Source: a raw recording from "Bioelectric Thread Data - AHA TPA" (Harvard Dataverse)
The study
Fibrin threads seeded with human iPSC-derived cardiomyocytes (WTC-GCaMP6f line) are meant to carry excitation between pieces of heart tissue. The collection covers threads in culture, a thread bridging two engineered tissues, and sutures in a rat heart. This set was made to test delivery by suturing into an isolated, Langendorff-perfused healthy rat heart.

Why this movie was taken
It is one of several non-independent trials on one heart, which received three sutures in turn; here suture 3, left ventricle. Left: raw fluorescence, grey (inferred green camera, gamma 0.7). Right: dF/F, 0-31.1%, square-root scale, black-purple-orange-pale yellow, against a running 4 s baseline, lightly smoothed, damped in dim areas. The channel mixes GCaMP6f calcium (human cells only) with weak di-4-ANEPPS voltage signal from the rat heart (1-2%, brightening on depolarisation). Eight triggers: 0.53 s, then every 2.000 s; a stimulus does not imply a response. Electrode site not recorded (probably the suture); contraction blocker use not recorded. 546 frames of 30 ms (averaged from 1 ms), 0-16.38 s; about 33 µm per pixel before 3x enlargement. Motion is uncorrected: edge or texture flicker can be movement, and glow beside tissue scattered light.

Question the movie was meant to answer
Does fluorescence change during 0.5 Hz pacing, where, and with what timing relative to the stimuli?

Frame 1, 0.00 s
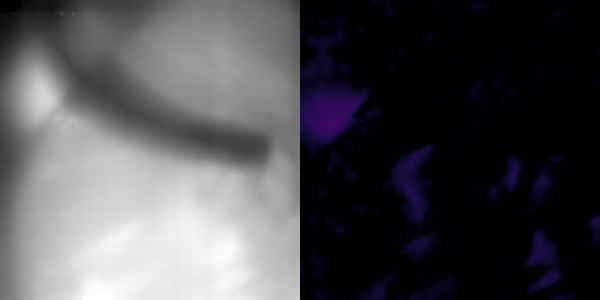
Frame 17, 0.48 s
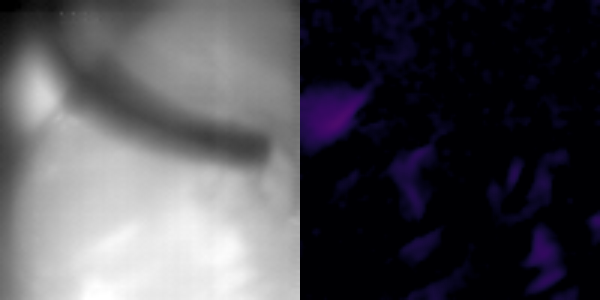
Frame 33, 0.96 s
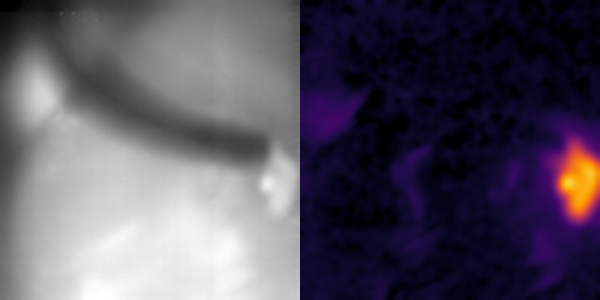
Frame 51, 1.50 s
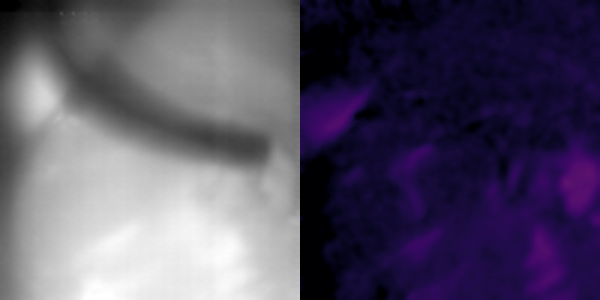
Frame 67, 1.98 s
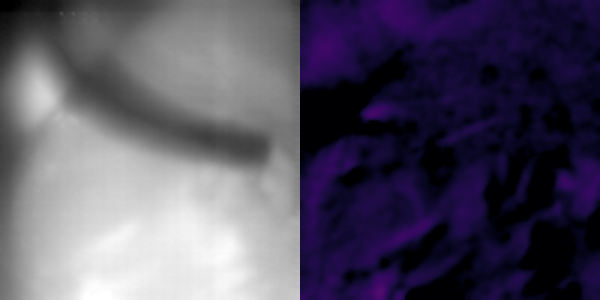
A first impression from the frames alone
Graft and host run as two independent rhythms in contact: 1:1 paced human calcium transients on top of an undisturbed rat rhythm. Seen: the clump gives one large GCaMP6f transient after each of eight triggers and stays silent through the rat flashes between them (1.50, 1.86, 4.18 and 6.52 s). The notes record 49 rat beats at a steady 0.332 s that neither triggers nor human transients advance. Inference: the graft survived suturing and is excitable, but shows no effective coupling in either direction. The small clump may be unable to supply enough current to the ventricle, or fibrin or injured tissue may separate the two. The host-to-graft failure is the more informative half, because a large ventricle should easily supply enough current if gap junctions existed. This was the study's aim, so it is a clear negative and not a surprise.

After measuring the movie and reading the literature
Human graft and rat heart beat independently
One clump of human heart cells beside the pacing electrode answered all eight electrical pulses while the rat heart kept its own rhythm, but the clump did not move with the heart, so the two may never have been properly joined.

What cannot be tested comes first: junctions, attachment and what lies between clump and heart. Everything here is one clump on one heart.

The observation is right. Human cells beside the electrode answer 8 of 8 pulses with a large calcium transient, while the rat ventricle beats 49 times at 0.332 s. In 24 rat beats that reached the rested clump, none evoked a transient; the same fit recovers all eight paced ones. Movie 020 gives 0 of 19. Rat timing shifts by -0.1 +/- 1.0 ms after graft onset.

Two parts of the reading need narrowing. First, this movie barely tests the rat's immunity to the pulses. Two seconds is almost exactly six rat cycles, so all eight pulses landed 10-62 ms after a rat upstroke, when the ventricle is likely refractory. Sister movies fill the gap: in 020 and 023, 16 pulses fell at least 134 ms after a rat beat and none shortened the rat interval. Movie 019 is the positive control: every pulse had a rat beat within 10 ms and then a pause, with no graft transient. The electrode was logged as repositioned before 020, which changed the tissue it drove. Graft onsets over four movies span most of the rat cycle without consistent shift, though single shifts reach 14 ms.

Second, "in contact" is not supported. Between transients, myocardium next to the clump makes small movements that the clump does not share: slopes of -0.24 to -0.03 in three movies, against 0.86-1.05 for the heart and 0.77-1.04 when the clump image is artificially moved. Against a simple reading, these movements are only about 2 um, slopes are slightly negative, and a 30% shared motion would be hard to see. My inference is that a piece of thread is held at the electrode and barely joined to the ventricle. Electrode pressure on a touching clump remains possible.

Too little current from a small clump explains one direction only. Refractoriness is a partial caution: at 1.5 Hz the clump dropped 2 of 24 pulses, so it could not follow 3 Hz one to one, but when rested it should have answered some rat beats.

The 30 ms averaging cannot make either rhythm, but hides small timing shifts, and a flat view cannot show depth.

No paper was found; the record mentions shearing and preserved conduction, not coupling. Nearest is PMC12477673, where acute human grafts entrained in 1 of 9 non-contracting rabbit hearts. Uncoupled epicardial patches on rat hearts are also known (PMC4498815). Only the setting is new. This is an ordinary negative and should not be quoted as failure of a formed junction.

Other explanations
(a) The clump touches myocardium but has no working junctions (acute graft, fibrin or injured tissue between): about 24%. For: acute human grafts in contraction-blocked rabbit hearts entrained in only 1 of 9 (PMC12477673), and electrode pressure could hide shared motion. Against: no shared motion in 3 movies. Needs a side view or histology, which cannot be done here.
(b) Junctions exist but the clump is too small a current source: about 3%. Explains graft-to-host failure only. Against: the large ventricle drove the rested clump in 0 of 43 beats.
(c) Graft refractoriness hides host-to-graft coupling: about 2%. For: in 024 the clump answered 22 of 24 triggers at 1.5 Hz, latency reaching 186 ms before the first drop, so 1:1 at 3 Hz is implausible. Against: 2:1 or 3:1 responses should appear in the rested clump and did not.
(d) Display, averaging or excerpt artefact: about 1%. Rhythms are present in the raw panel, and the same detector sees the 019 captures. Averaging 1 ms to 30 ms frames could not create or erase a 0.36 s transient or a 0.33 s rhythm, but hides timing shifts below a few ms. A flat projection cannot show depth, so it could make a clump above the heart look as if it were in contact.
(e) Stimulus artefact or movement of the clump: rejected by onset delay, spread, slow decay and dropped responses.

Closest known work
Nearest, opened: PMC12477673 (opening 12,000 characters plus keyword passages). Mini engineered human tissues acutely implanted in Langendorff rabbit hearts. Same: human iPSC cardiomyocytes, acute, graft calcium compared with host rhythm; entrainment in 1/9 hearts without contraction. Its model gives field coupling across a 25 um gap and failure at 100 um. Differs: spontaneous grafts, rabbit, sub-epicardial pocket, 2:1-4:1 entrainment in 5/6 contracting hearts.
PMC4498815 (opened passages): human GCaMP3 epicardial patches on rat hearts active but uncoupled in 6 of 6 detected at 4 weeks, with scar between; detected intramyocardial grafts coupled. Differs: 4 weeks, infarcted hearts, spontaneous graft rhythm.
PMC7523067 (opened passages): GCaMP3 human grafts in injured guinea pig hearts, some independent of the host; warns of host voltage light in graft regions. Differs: 2 weeks, injected cells.
PMC13382989 (opened passages): review, poor coupling can isolate transplanted clusters.
Left as new: only the setting, a sutured thread fragment locally paced on one healthy rat heart.

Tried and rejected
First motion test was contaminated by the next transient, and the random-time null in a check is invalid because of the 6:1 rhythm; both were replaced by regression with injected motion, then repeated in 3 movies with rat-flash frames removed and block bootstrap.
Rat intervals after triggers in 020 looked longer (mean 0.344 against median 0.339 s); a local fit gave 0.1 +/- 1.4 ms, so probably a 30 ms sampling effect.
Largest single rat shifts after graft onset were 7.7 ms (020), 12.4 ms (023) and 14.2 ms (024), with means of -0.1 to 0.3 ms; small effects are not excluded.
Early rat beats in 020 (5.80 s) and 023 (12.25 s) came about 1.2 s and 0.6 s after graft onset, once each; not counted as coupling, but two events cannot settle it.
A possible rat capture at 57 ms in 019 follows an irregular beat and is ambiguous; it is why I call the 10-62 ms window only likely refractory.
A check host-beat averages for 023/024 are dominated by the paced transient and not used. The 1 ms data were not available.

